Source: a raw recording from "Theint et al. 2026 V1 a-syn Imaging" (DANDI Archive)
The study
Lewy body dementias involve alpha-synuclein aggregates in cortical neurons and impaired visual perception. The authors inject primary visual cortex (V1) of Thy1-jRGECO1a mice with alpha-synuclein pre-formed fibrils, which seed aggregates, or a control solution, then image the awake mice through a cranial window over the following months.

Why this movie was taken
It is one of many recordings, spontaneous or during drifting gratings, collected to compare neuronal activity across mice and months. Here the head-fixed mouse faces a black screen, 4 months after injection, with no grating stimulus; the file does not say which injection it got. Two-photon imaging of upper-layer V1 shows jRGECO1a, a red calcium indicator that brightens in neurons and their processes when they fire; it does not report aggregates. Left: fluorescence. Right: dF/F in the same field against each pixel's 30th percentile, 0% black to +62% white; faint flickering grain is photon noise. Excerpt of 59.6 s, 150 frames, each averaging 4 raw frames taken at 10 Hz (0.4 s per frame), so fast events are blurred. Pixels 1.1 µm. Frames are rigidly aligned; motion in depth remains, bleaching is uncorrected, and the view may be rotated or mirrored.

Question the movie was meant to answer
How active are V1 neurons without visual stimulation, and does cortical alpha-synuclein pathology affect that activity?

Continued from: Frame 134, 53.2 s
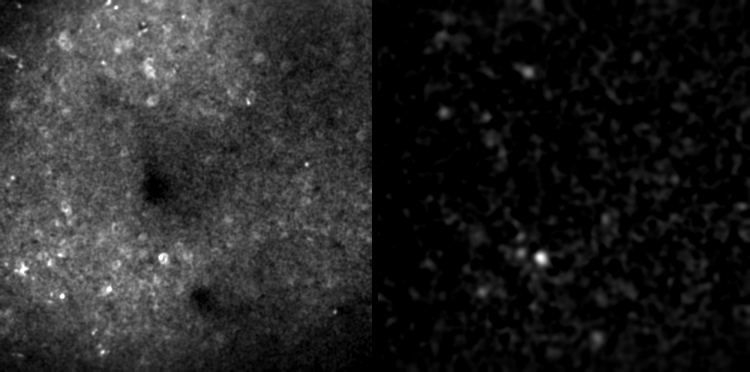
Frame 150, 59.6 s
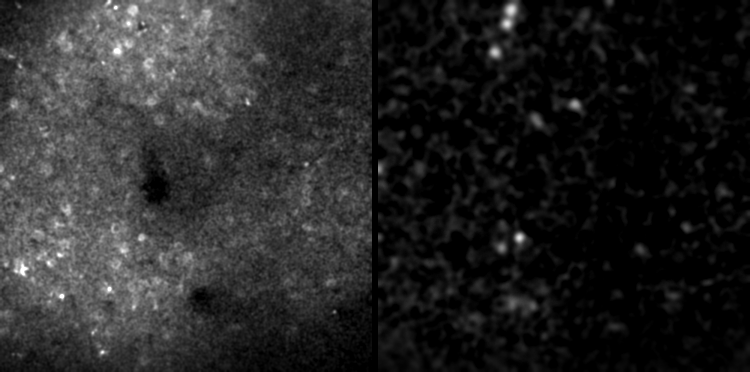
V1 ends the recording as it ran throughout, with brief firing by changing sets of neurons and a diffuse swell that recruits few of them. The soma left active at 53.2 s is lost in a near-complete lull at 54.4 s, bright again at 55.2 s as weak neuropil signal returns, and gone by 56.4 s, which fits two bursts. On either side of that lull single cells fire at the top of the scale against an almost empty background, one at 54.0 s and a different one at 54.8 s, so strong spiking does not need visible shared drive.

Another soma is bright at 56.4 s, faint at 57.6 s and bright again from 58.0 to 58.8 s, while a distant cell fires at 57.6 s with neuropil low. At 58.0 to 58.4 s neuropil rises across most of the field with only a few strong somata, again compatible with largely subthreshold input. By 59.6 s it has subsided, yet three close somata and a separate neighbouring pair fire, perhaps through shared local input. The pair's stronger member was also active at 58.8 s without the weaker one.

Spontaneous activity is thus sparse and intermittent here, but without the injection identity or a comparison mouse, it cannot be attributed to alpha-synuclein.

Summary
Excitatory neurons in upper-layer V1 spike when recurrent, thalamic and arousal-related inputs combine to push them past threshold. Calcium entry then brightens jRGECO1a, in single somata and, pooled across many axons and dendrites, in the neuropil. In Thy1-jRGECO1a mice the signal halves in 0.1 to 0.2 s (PMC6181368), so a cell bright for several frames was probably still spiking. With no grating, this network switched between sparse firing, diffuse swells and lulls. Broader recruitment came at 1.2–1.6, 12.8, 16.8, 23.6, 27.6 and 29.6 s, from about eleven cells to about twenty at 27.6 s, and mostly collapsed within a second. Other rises (5.6, 36.4, 40.0, 58.0 s) had fewer strong cells, perhaps because input stayed largely subthreshold. Lulls were deepest at 10.0–10.4 s and nearly as deep at 49.2–50.0 s; single neurons fired strongly in other quiet stretches (2.8, 20.4, 54.8 s). Some cells fired again and again, one in about a quarter of all frames. Slight changes in the tissue pattern accompanied the events at 1.2–1.6, 23.6 and 27.6–29.6 s, so small depth shifts may have altered which cells appeared there. Most other swells and lulls showed no such change, and the steadiest bright points hardly varied, so most of these swings are probably neural.

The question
The movie answers the first half partly and the second not at all. V1 neurons are clearly active without a grating: usually only about five somata stand out in a frame, with brief wider recruitment (1.6, 16.8, 27.6, 29.6 s) and diffuse rises with few strong cells (36.4 s). Firing rates cannot be read from it, because 0.4 s averaging hides short events and dF/F is not a spike count. Whether alpha-synuclein pathology changes this activity cannot be judged: the injection is unknown, aggregates are not reported, and two other mice imaged the same way, which show a similar mix of sparse firing and swells, also have unknown injections. In somatosensory cortex, fibril seeding from the striatum raised spontaneous activity after nine months (PMC8643497); that comparison needs groups of identified mice.

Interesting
First, the broad events seem to draw on two largely separate sets of neurons. About half of the cells at 1.6 s fire again at 27.6 s and many at 29.6 s, but none of them at 16.8 or 23.6 s, whereas 6.4, 12.8 and 16.8 s share members with each other. These could be recurring assemblies. Confidence in the repetition is good, in the cause low to moderate, because a small depth shift at 1.2–1.6 and 27.6–29.6 s could expose the same cells each time. Volumetric imaging, then single-cell photostimulation, would test this.

Second, neuropil leads strong somatic firing at 4.4–5.6 and 27.2–27.6 s, a few somata lead at 16.4–16.8 and 28.8–29.6 s, and both start together at 10.8 s. Events may start from outside input or from local cells. Arousal or movement is a candidate, although in full darkness V1 excitatory cells responded little to locomotion (PMC5030095). Confidence is low to moderate at this frame rate; faster imaging with pupil and locomotion tracking and axon-targeted sensors could separate these.

Third, several small bright points persist throughout with little dF/F. They may be sensor accumulated in lysosomes, as reported for jRGECO1a, including Thy1 lines (PMC4846379, PMC6181368), or autofluorescent material. Their steadiness is fairly certain, their identity is not; spectral imaging and lysosomal plus phospho-synuclein staining of the same field would help.

